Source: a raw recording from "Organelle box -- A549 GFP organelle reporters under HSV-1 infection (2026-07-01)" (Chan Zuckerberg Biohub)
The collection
Live A549 human lung adenocarcinoma cells, each well carrying one GFP-tagged organelle marker, were left uninfected or given mCherry-tagged herpes simplex virus 1 (HSV-1) at MOI 3, to record organelles and cell state over time. For this marker there are 16 infected fields (well B6) and 9 uninfected fields (well A6). Fields of one well may overlap and are not independent replicates.

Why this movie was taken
It is one infected field from B6, not chosen for what it shows. Top left: GFP-tagged CLTA, a marker for clathrin-coated vesicles (maximum projection, which may not span the cells' whole depth). Top right: label-free phase reconstructed from brightfield, one plane. Bottom left: the virus's mCherry, which fills infected cells, one plane. Bottom right: Hoechst (DNA), one plane. Seven frames at 0, 3, 6, 9, 12, 15 and 18 h after virus was added; 0.351 µm per pixel; spinning-disk confocal. Fluorescence is shown at gamma 0.7 with fixed contrast; the brightest parts can saturate. There is no correction for bleaching, drift or focus. Cells can move, divide or detach unseen between frames.

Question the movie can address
Do the CLTA signal, cell shape, nuclei and viral mCherry change over 18 h after virus is added, and if so when and in which cells?

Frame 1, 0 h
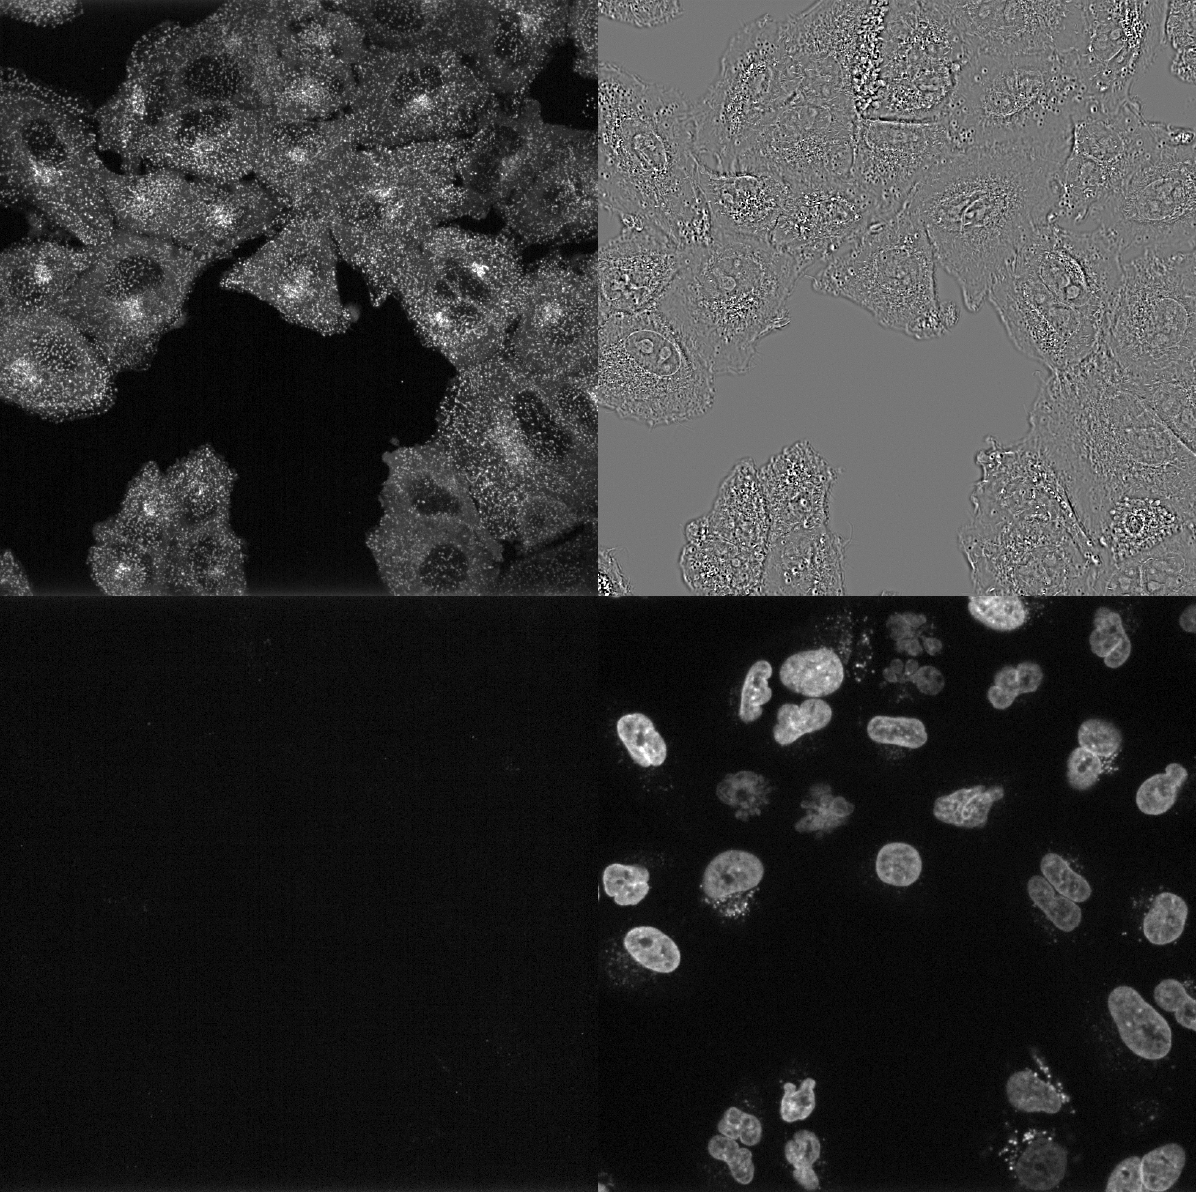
These A549 lung epithelial cells are at their pre-expression baseline. CLTA is a clathrin light chain: with heavy chain it forms the coats that bud vesicles inward from the plasma membrane and carry cargo from the trans-Golgi network and endosomes. Both pools are visible, as fine puncta scattered across each spread cell and a brighter cluster beside most nuclei, probably Golgi and recycling membranes. The dimmer haze is probably unassembled CLTA plus out-of-focus coats, and total signal differs between cells.

From other work, HSV-1 enters by membrane fusion or after endocytosis, sends capsids along microtubules to the nucleus, replicates its DNA there, and takes its final envelope from trans-Golgi (PMC3066548) or recycling endocytic membranes (PMC8262985). The experiment therefore asks whether infection disturbs clathrin traffic as it remodels the nucleus and cell shape. mCherry reports viral gene expression rather than entry. Its channel now holds only faint specks, which uninfected cells show too and which often sit on Hoechst-positive cytoplasmic specks, so they are probably autofluorescent lysosomes rather than virus; which cells have taken up virus cannot be told.

The cells are flat and attached, forming an incomplete sheet with open gaps. Several nuclei are already lobed, paired or broken into clusters, as in uninfected fields, so abnormal nuclear shape alone cannot later be blamed on virus.

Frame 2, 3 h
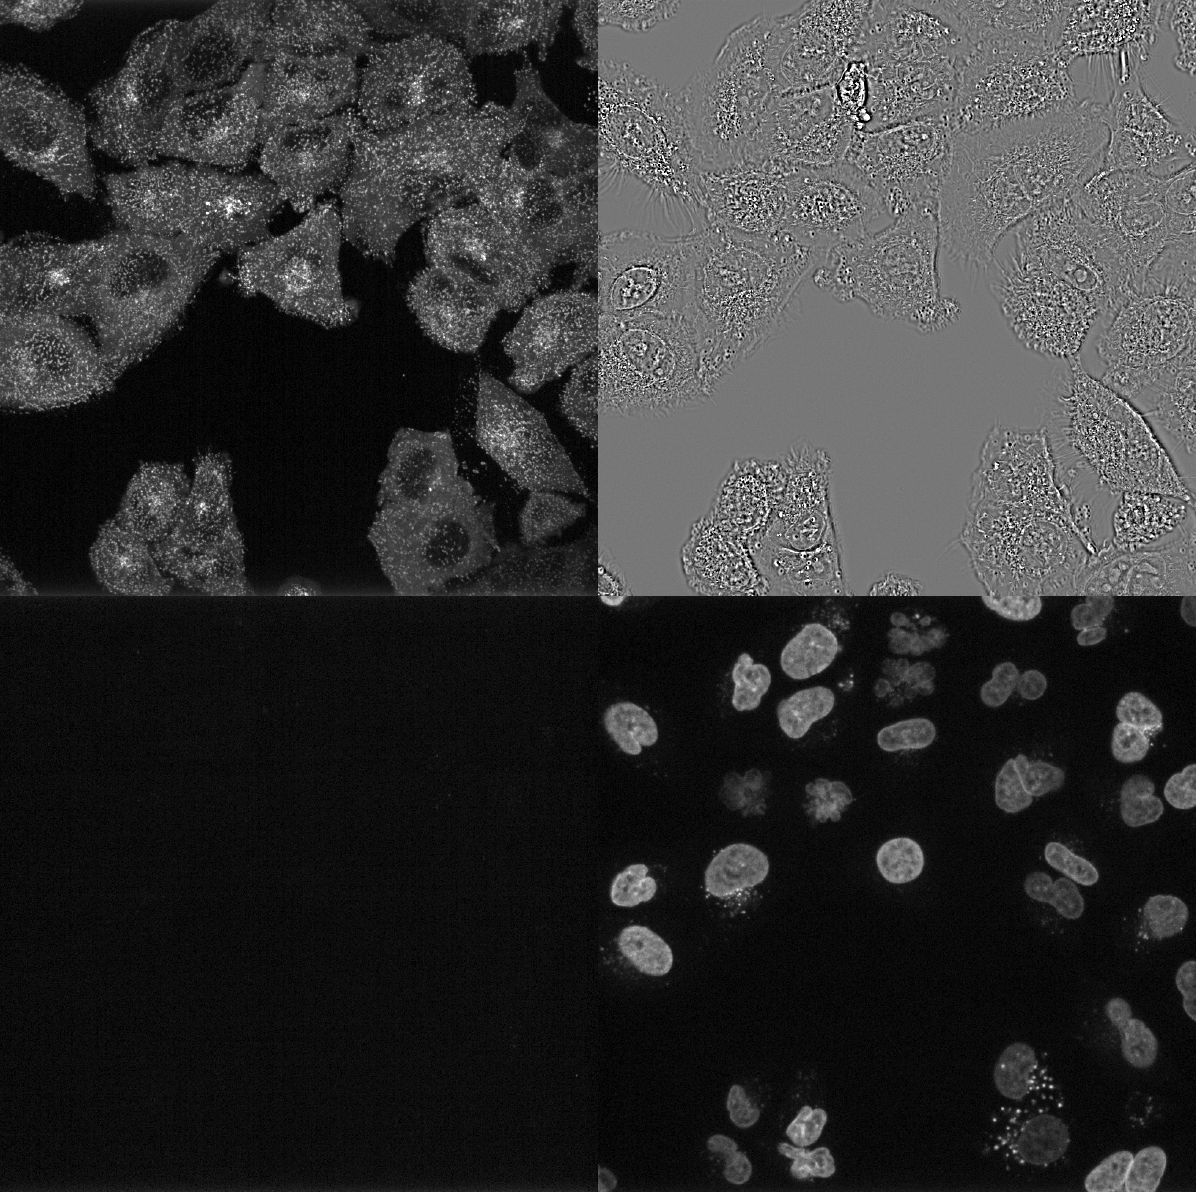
The infection is still silent at the reporter level: no cell shows clear mCherry at 3 h. That is expected if virus is entering or starting early transcription, since the fluorescent protein must also accumulate and mature, so uptake remains unknown.

What changes is cell adhesion and position. Along the right of the sheet, cells draw in their margins and separate. One broad cell there becomes a narrow wedge, leaving thin retraction fibres and CLTA-positive specks on the vacated substrate, probably membrane left at adhesions as actomyosin pulled the edge in. Its nucleus, if this is the same cell, goes from a smooth oval to a smaller body with a bud. Most other cells stay spread. The cells' cover falls from about 71% to 66% of the field, whereas uninfected sheets spread over the same interval; but two other infected fields have not contracted yet, so local motility and an early viral effect both remain possible.

Clathrin still forms puncta and juxtanuclear clusters, though many look dimmer; fewer assembled coats, bleaching or focus could each account for that. Lobed and clustered nuclei persist, shifting and turning without a field-wide change in chromatin.

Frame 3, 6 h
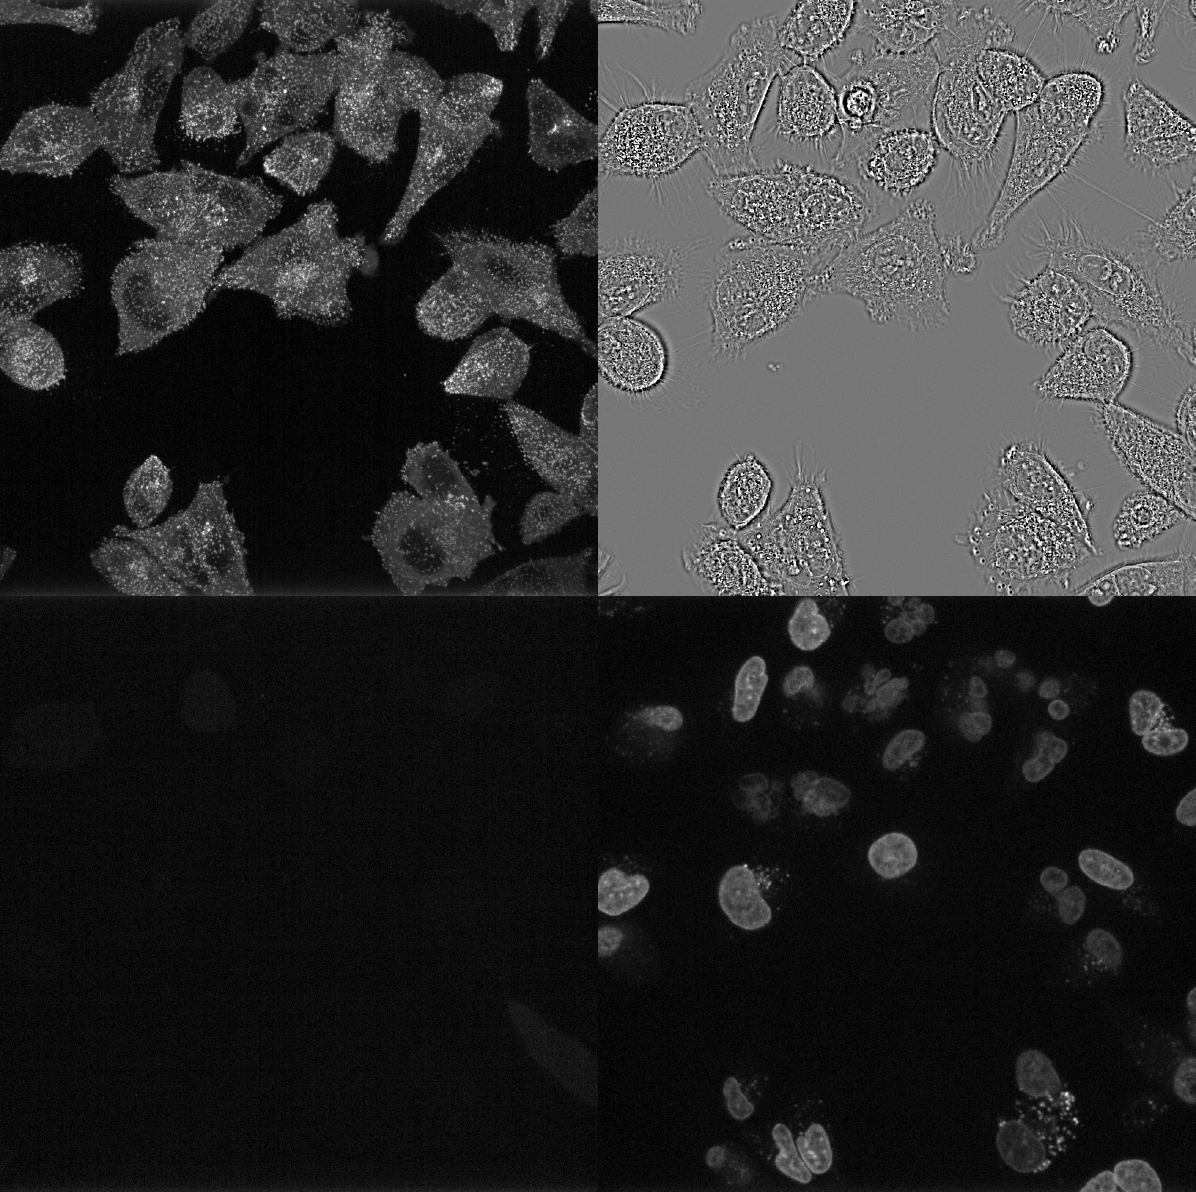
Infection has now reached detectable viral gene expression in a few cells, and the sheet is coming apart. Faint mCherry fills the wedge-shaped cell that had retracted by 3 h, two contracted cells at the upper left and, about as faintly, a compact cell at the upper right. This makes a viral contribution to that early retraction more plausible, though it does not prove it.

Contraction is much wider than the reporter. Many upper and left-hand cells have pulled in from neighbours, become compact or rounded, and left radiating retraction fibres, and cell cover drops to about 49% of the field. Uninfected sheets close their gaps over the same 6 h, so ordinary motility does not explain it; reporter-negative round cells may be infected but below detection, or stressed by exposure to the inoculum. In other work HSV-1-infected cells round up, while the viral pUL7–pUL51 complex stabilises focal adhesions and slows this (PMC5215335). The central cell and the lower-right pair remain spread.

CLTA still forms puncta, so clathrin coats probably persist. Juxtanuclear clusters are less distinct in several cells, while puncta crowd compact cell bodies and edges. Rounding concentrates the projected signal, so this need not mean more endocytosis. Many nuclei look smaller or dimmer, but rounding may have lifted them out of the single Hoechst plane.

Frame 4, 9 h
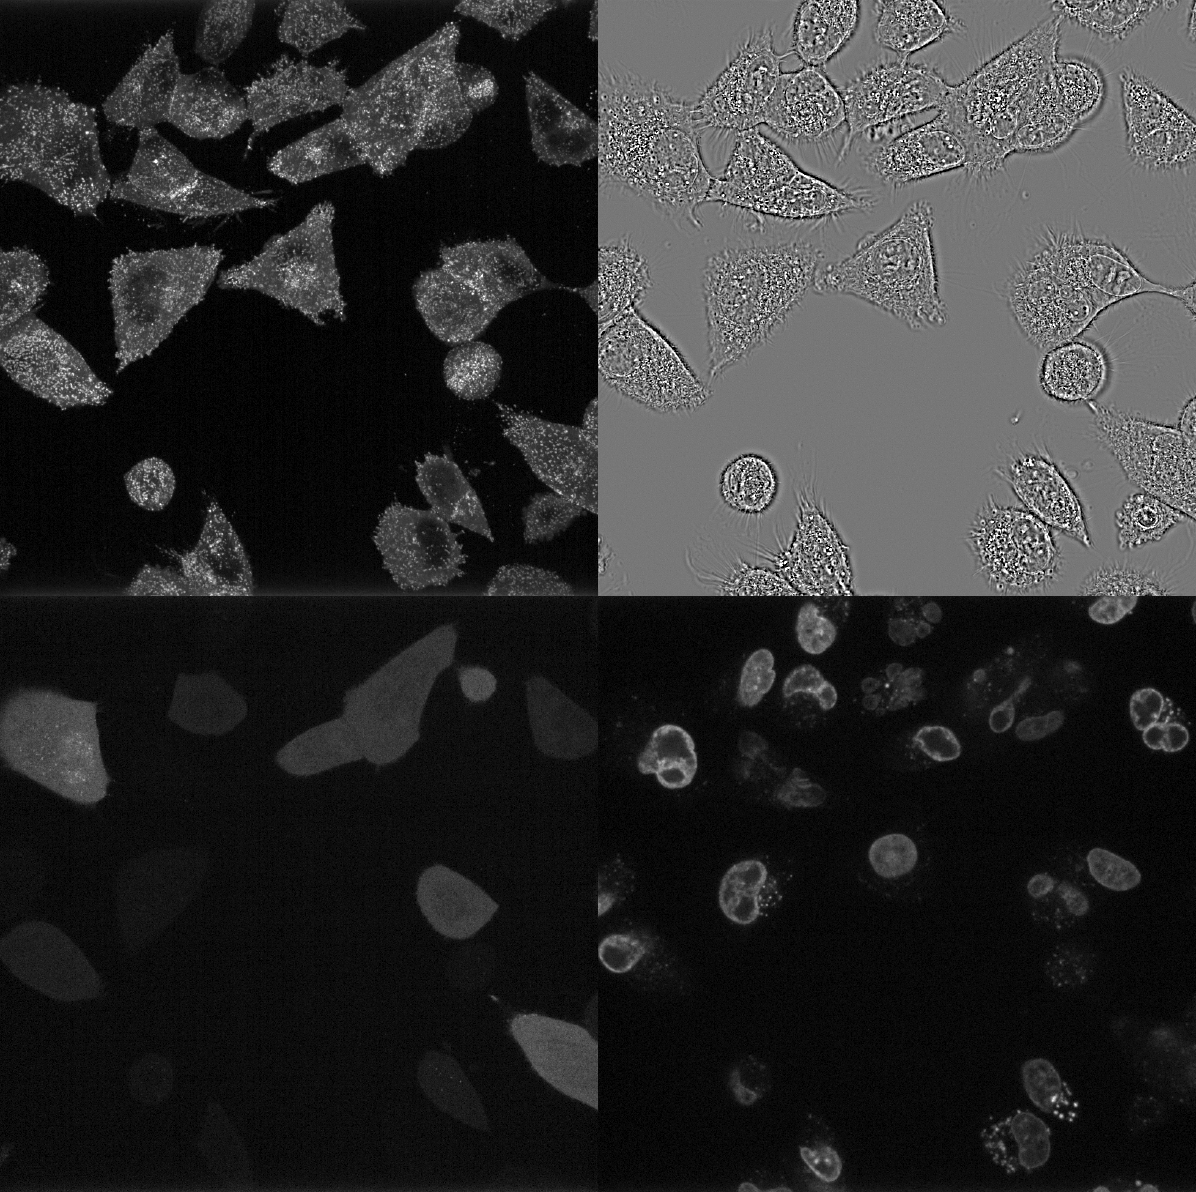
Infection has moved into widespread viral gene expression, and the host nuclei now show it. mCherry fills many more cells and is strongest in two of the first to express it, while others are faint, so cells are out of step. Viral protein is already collecting in nuclei: in the bright upper-left cell mCherry is about 1.5 times stronger over the nucleus than in the cytoplasm, with fine specks in both, and the faint upper cell of the lower-right pair has a few nuclear specks. In several reporter-positive cells, including the faint one left of the central cell, Hoechst now outlines the nuclear rim around dark interiors. In other work, expanding HSV-1 replication compartments push host chromatin to the edge (PMC6832731), the likely process here; uninfected nuclei keep their texture. The reporter-negative central cell keeps an evenly stained nucleus, as does the negative neighbour of the bright cell at right.

Contraction is not one-way: two compact cells at the left have spread again despite expressing mCherry, so the 6 h rounding was not simply terminal damage. Two other cells round up, with only weak reporter.

Clathrin coats persist. In the two brightest cells, CLTA puncta are scattered without an obvious juxtanuclear cluster, whereas the central cell keeps one. Dispersed trans-Golgi or endosomal membranes could explain this, but so could cell shape.

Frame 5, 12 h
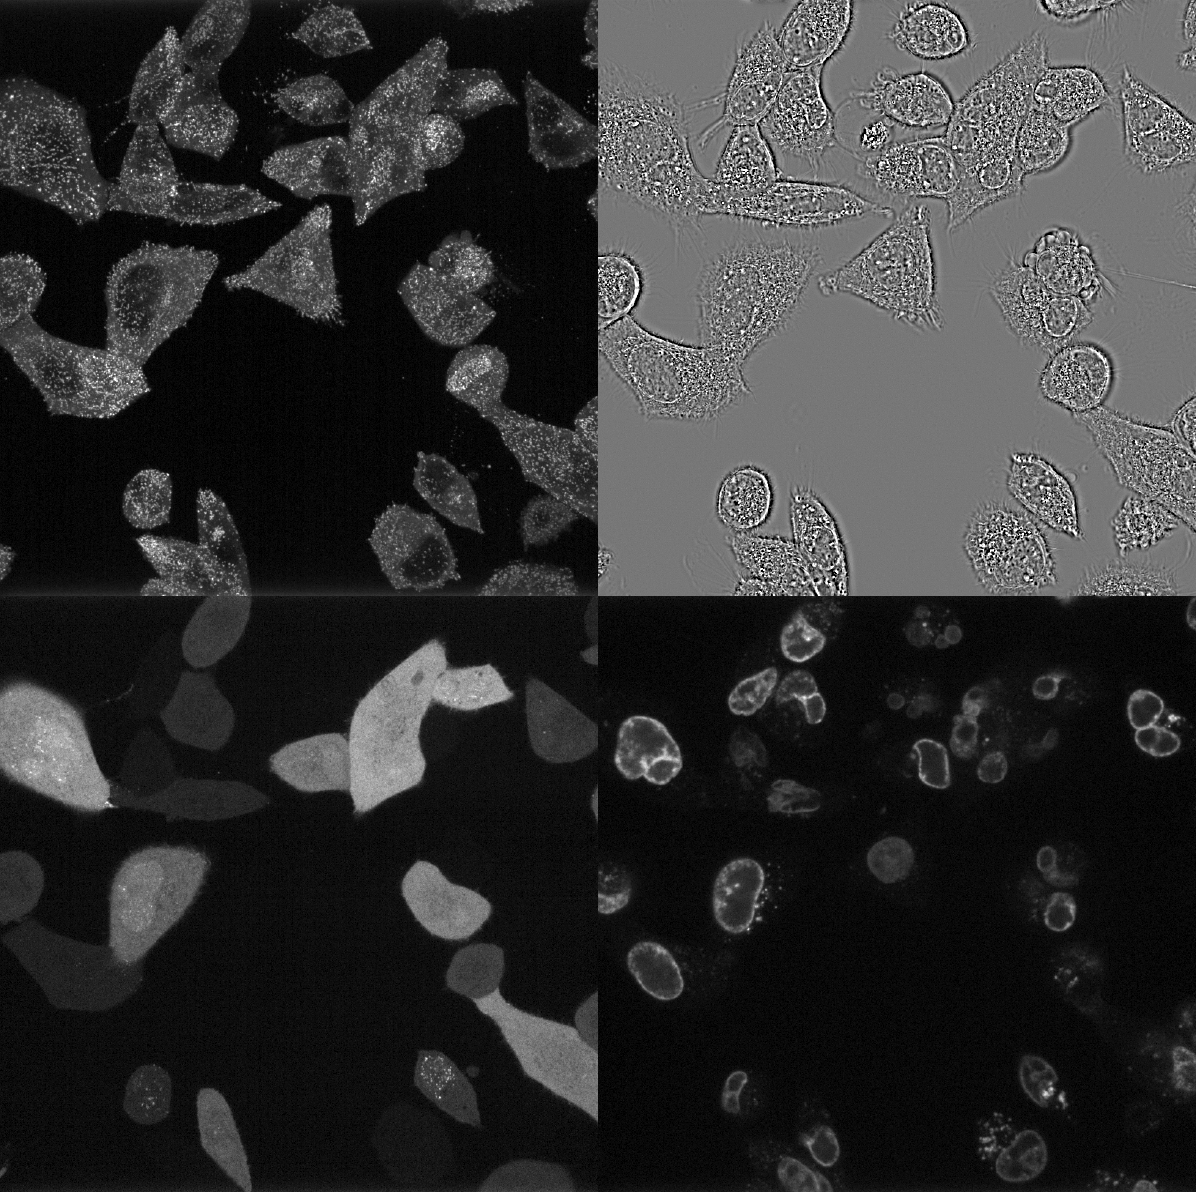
Infection has entered a phase of strong viral protein accumulation. mCherry rises steeply in most cells positive at 9 h and newly appears, faintly, in others, so cells remain out of step. The cell left of the central one goes from barely detectable to bright, with signal concentrated and speckled over its nucleus, perhaps viral protein gathering at replication or assembly sites. That nucleus has swollen into a large oval with a bright Hoechst rim, its section growing from about 300 to 380 µm². The lower-left cell's nucleus also looks larger and rimmed although its mCherry has hardly risen, so chromatin margination does not simply track reporter level. The negative central cell stays spread with an even nucleus.

Shape and expression are also uncoupled: a small round positive cell at the upper right has spread while brightening, whereas the neighbour of the bright right-hand cell loses its long process and blebs just as its first, barely detectable mCherry appears. Infection is therefore the likelier cause of that blebbing, though apoptosis or other stress is not excluded.

CLTA puncta persist throughout, now in radiating rows in the bright left cell, perhaps along cytoskeletal tracks; clathrin coats evidently survive heavy expression.

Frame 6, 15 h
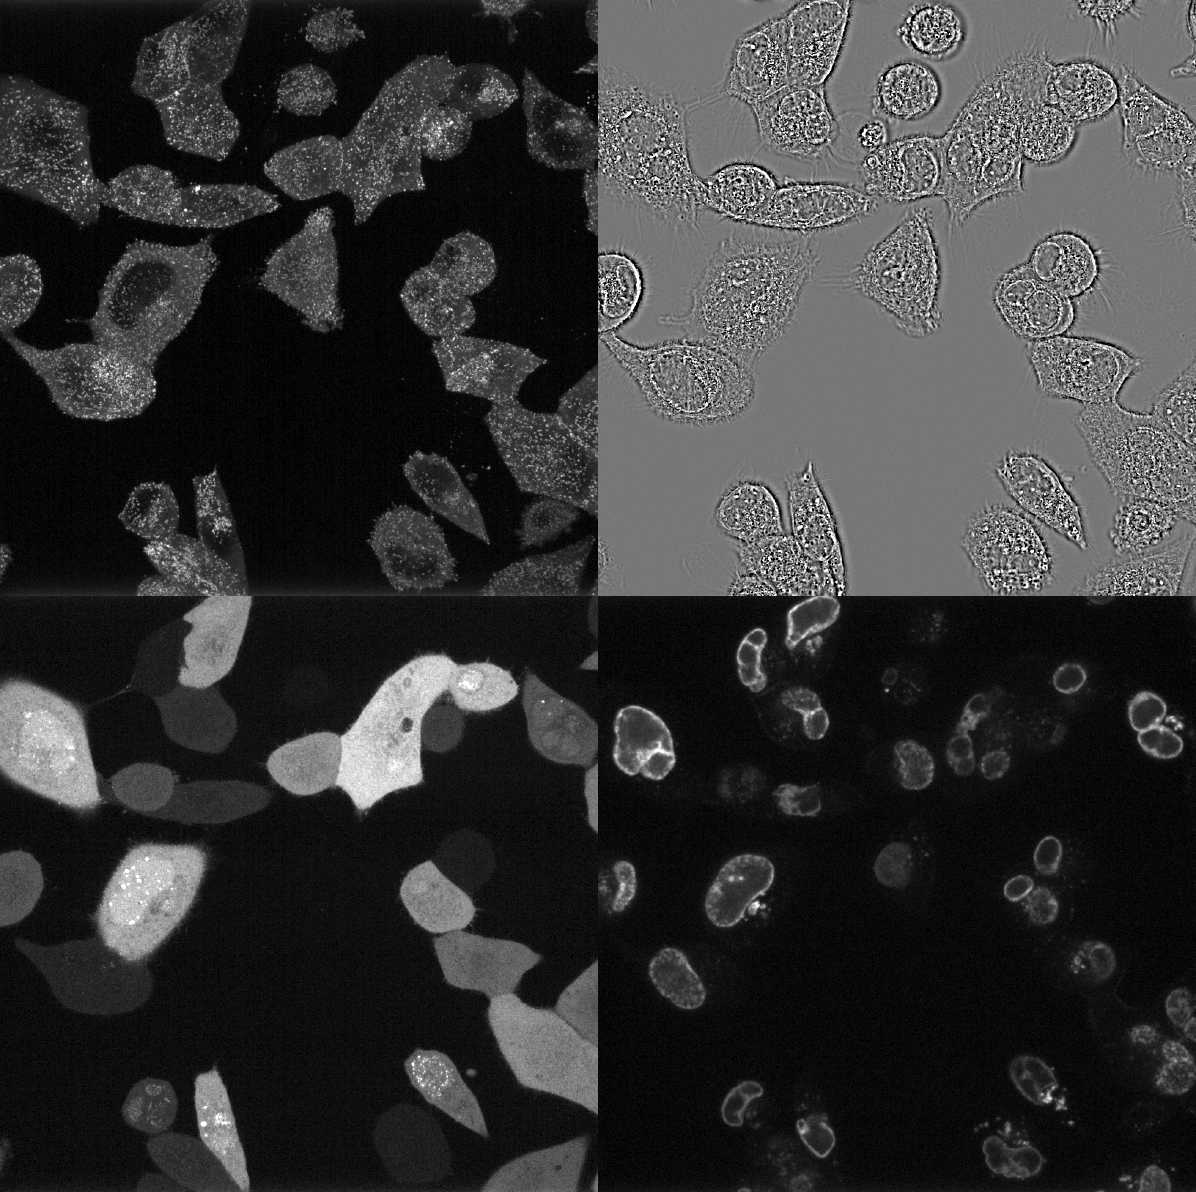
Infection moves deeper into late-stage protein accumulation, and its nuclear organisation becomes clearer. In the cell left of the central one, mCherry rises sharply and the fine nuclear speckle becomes large, bright foci within a nucleus that keeps growing, to about 440 µm² in section, and whose chromatin still lines the rim. Concentrated nuclear mCherry also sharpens in the small upper-right cell and the lower-right spindle cell. These are probably sites where viral protein collects, perhaps for capsid assembly, but aggregates are possible.

The central cell stays mCherry-negative with no chromatin rim, but it is not unchanged: its juxtanuclear CLTA cluster fades into an even scatter, its nucleus is smaller and dimmer in the Hoechst plane, and its left process has withdrawn. Silent infection, stress or a focus shift could each explain this.

The neighbour that blebbed at 12 h is now smooth, round and clearly mCherry-positive, with a rimmed nucleus, so its blebbing was not terminal apoptosis. Below the bright right-hand cell, a round positive cell re-spreads while brightening.

CLTA coats persist. In the cell with nuclear foci the puncta are slightly dimmer but no more blurred into haze, so coat disassembly is not evident. The lower-left cell, still weakly positive, changes little in footprint but draws out a tail and gathers CLTA into a denser patch beside its nucleus.

